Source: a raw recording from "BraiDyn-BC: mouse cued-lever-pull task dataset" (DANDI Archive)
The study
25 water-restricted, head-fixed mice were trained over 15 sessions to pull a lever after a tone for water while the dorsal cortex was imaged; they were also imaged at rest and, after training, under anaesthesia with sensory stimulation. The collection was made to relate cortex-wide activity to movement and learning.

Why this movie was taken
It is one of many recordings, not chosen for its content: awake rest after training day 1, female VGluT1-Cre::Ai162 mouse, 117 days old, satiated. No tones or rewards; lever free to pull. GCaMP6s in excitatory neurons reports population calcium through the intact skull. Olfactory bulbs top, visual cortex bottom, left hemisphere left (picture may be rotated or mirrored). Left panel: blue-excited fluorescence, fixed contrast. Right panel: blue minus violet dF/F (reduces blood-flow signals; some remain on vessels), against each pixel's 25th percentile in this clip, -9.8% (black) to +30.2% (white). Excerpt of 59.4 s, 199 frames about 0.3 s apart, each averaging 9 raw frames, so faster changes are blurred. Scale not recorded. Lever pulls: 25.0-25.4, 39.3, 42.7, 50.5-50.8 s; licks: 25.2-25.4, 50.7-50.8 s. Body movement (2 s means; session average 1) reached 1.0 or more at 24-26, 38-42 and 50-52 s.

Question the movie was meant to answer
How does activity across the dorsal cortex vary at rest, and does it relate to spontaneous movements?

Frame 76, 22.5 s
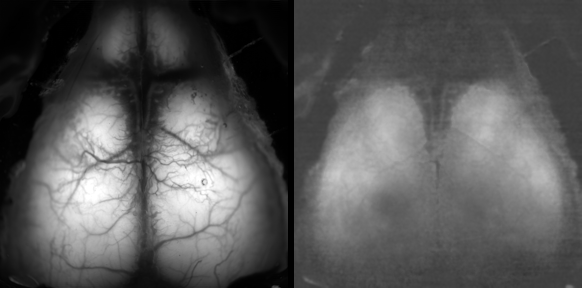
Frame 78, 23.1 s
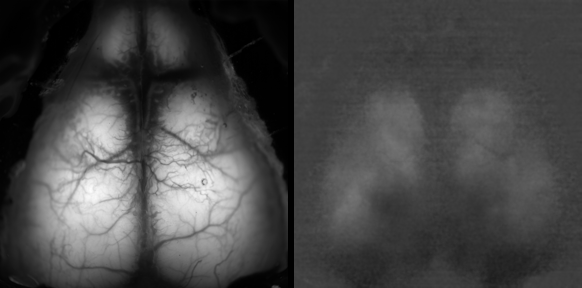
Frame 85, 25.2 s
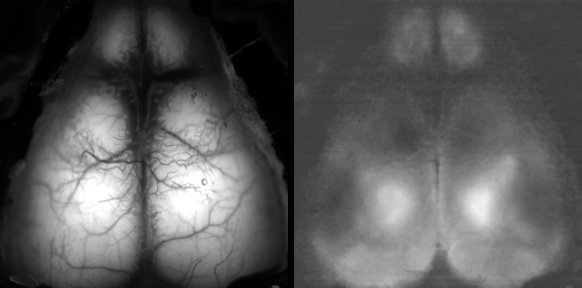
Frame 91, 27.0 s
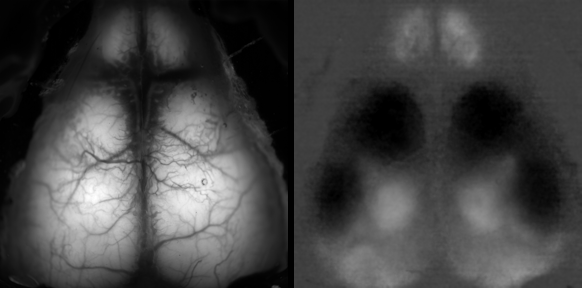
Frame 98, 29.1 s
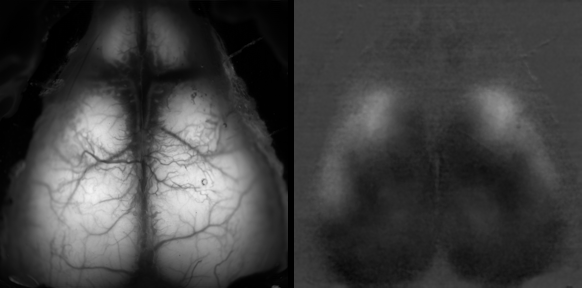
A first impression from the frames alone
Post-movement suppression begins in the same barrel–medial frontal pair that is co-active at rest. Seen: at rest, barrel and medial frontal patches brighten together (17.1, 39.0, 55.8 s). Around every pull the same two territories become the focal dips (25.2-27.0, 40.5, 44.1, 51.3 s) while posteromedial body patches and visual cortex are high, and after the first two pulls they reach the display floor. Established: movement usually raises activity widely in dorsal cortex, so a deep bilateral drop in excitatory calcium in motor and barrel cortex is not the default expectation. Inference: one cortico-cortical or thalamic loop may lose shared drive, or be inhibited, as a resting mode ends. A simple alternative is that whisking stops after the movement.

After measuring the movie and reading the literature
Whisker areas go quiet after spontaneous movement
In one resting mouse, a touch area for the whiskers and a frontal area that normally flicker together both went quiet for about two seconds after each of three body movements, but this was weaker the day before and not clear in three other mice.

What speaks against a broad claim comes first. The dip was not clearly seen in three other mice, nor in the same mouse during the task. In the same mouse's rest movie a day earlier it was shorter, and in raw blue both areas stayed low for three or more frames after only 1 of 5 bouts. Whisker and pupil tests, which the explanation needs, could not be run.

Within this movie the effect is real. At rest, barrel and medial frontal cortex in both hemispheres burst together every second or two. They stay positively correlated after removing the brain-wide average (0.28-0.42) and are opposed to the posteromedial body patch. That pairing appears in all six movies, four mice, so it is an ordinary resting network.

When the animal moves, body patch, visual cortex and olfactory bulb rise, and about a second later the barrel and frontal patches sink on both sides. This follows 3 of 3 movement bouts. In the corrected signal they reach the display floor after the first two.

Three corrections matter. First, the lock is to movement bouts rather than pulls: the 39.3 s pull starts at a local peak, and the 42.7 s pull ends a dip. Second, depth is inflated by the violet subtraction, since implied violet rises 5-6% in the dipping areas. Blue still shows focal onset dips, but its minimum (about -5%) barely passes ordinary troughs (-4.5%). What is unusual is duration: about 2 s, against one or two frames. Third, the onset map resembles the negative of the resting pair, but frontal seeds match best and the body-patch rise explains part of the fit.

The simplest reading, inferred, is that movement ends the quiet synchronous state and these areas lose their bursts. Added inhibition or loss of thalamic drive is untested. Whisking offset is not excluded; the fall beginning while bulb and body signals are high makes it somewhat less likely. Frame averaging cannot create a 2 s dip, but the excerpt's own baseline and its three bouts limit what can be said.

In the passages read, the dataset paper analyses rest sessions for pull counts; its pull-aligned maps (Fig. 7) come from a task session and could not be viewed. The nearest result is voltage imaging in which locomotion hyperpolarizes barrel cortex while limb cortex depolarizes. Others report falls in lateral M1 and medial M2 after motorized walking, and lost barrel synchrony with higher firing in whisking. What is left as new is the joint barrel-frontal form, in one mouse: a new case of a known kind.

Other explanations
1. Active inhibition or loss of shared thalamic/cortical drive in this pair (about 15%). For: corrected depth below rest troughs in this movie; onset map resembles the rest map. Against: blue depth is near the rest minimum; the best map seed is frontal and the body-patch rise explains part of the match. Seen: depth and maps. Untested: inhibition, thalamic input.
2. Whisking offset or whisker set-point (about 15%). For: BC is a whisker area and MF probably is. Against: the fall starts while body-patch and bulb signals are still high (26.1 s), and the bulb stays high through 41-43 s; this is indirect. Untested: no whisker video, so not excluded.
3. Blood-flow or correction artefact (about 5% for the onset, larger for depth and late focality). For: opposite violet changes, diffuse blue at 27-28 s; in day 0 only 1 of 3 onset maps is negative in blue. Against: in this movie onset dips are focal in blue, and violet is not down there at 27-28 s.
4. Baseline effect: zero is the 25th percentile of this excerpt and includes bursts, so absence of bursts reads as negative. It contributes and agrees with the best explanation.
5. Image motion: judged unlikely because dips are smooth, bilateral and area-shaped, but not measured.

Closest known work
Nearest: PMC5883328 (opened, passages). Voltage imaging in mice: arousal/locomotion only hyperpolarizes barrel cortex, depolarizes limb sensorimotor cortex, and depolarizes then hyperpolarizes V1 and auditory cortex. Same: barrel down, limb and visual up. Differs: locomotion, one hemisphere, no medial frontal region, no link to a resting pair. Left as new: only the joint barrel-frontal dip resembling the rest map, in one mouse.
PMC8253780 (opened, passages): whisking lowers correlation between the two barrel cortices, but 91% of neurons fire more. Opposite sign of mean firing.
PMC10120783 (opened, passages): widefield calcium; activity falls after motorized walking stops, particularly lateral M1 and medial M2. Differs: motorized locomotion; at spontaneous stopping the increases are maintained.
PMC7758730 (opened, passages): engagement lowers 3-6 Hz power, most in somatomotor cortex. Differs: power, not mean level.
PMC9671502 (opened, passages): self-initiated lever pulls; a negative phase before pulls. Differs: before, not after.
PMC8285666 (opened, passages): orofacial sensorimotor deactivation after a trained whisker cue. Differs: cue-driven, other area.
PMC12358812 (opened, passages): GABA imaging; no match.
PMC10263341, PMC6331430, PMC10860602: abstracts only.

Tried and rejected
- Dip present only in the corrected panel: rejected for onset in this movie (blue falls too), kept for depth and late focality, and not rejected for two of three day-0 dips.
- BC-MF pairing as a global-signal effect: rejected; positive after global-mean removal in 6 of 6 movies.
- Dip map uniquely matching the barrel seed: rejected; frontal seeds match best.
- General effect of movement across mice: not supported; load correlations are positive in three other mice. Load is known only as 2 s means and those mice moved more or differently, so a brief dip could be missed.
- Pull-locked effect: rejected (39.3 and 42.7 s).
- Could processing produce it? Averaging 9 raw frames blurs but cannot create a 2 s dip. There is no projection over depth to cause it. The excerpt sets the zero and holds only three bouts of a 10 min session, so chance selection of bouts cannot be excluded. Subtraction inflates the depth.
- Not measured: whisker, face and pupil video; image motion; sleepiness; full sessions. Corrected values are clipped at floor and ceiling. About 2% of left-panel pixels saturate at peak, so body-patch blue peaks are lower bounds, and implied violet there is uncertain when it saturates.

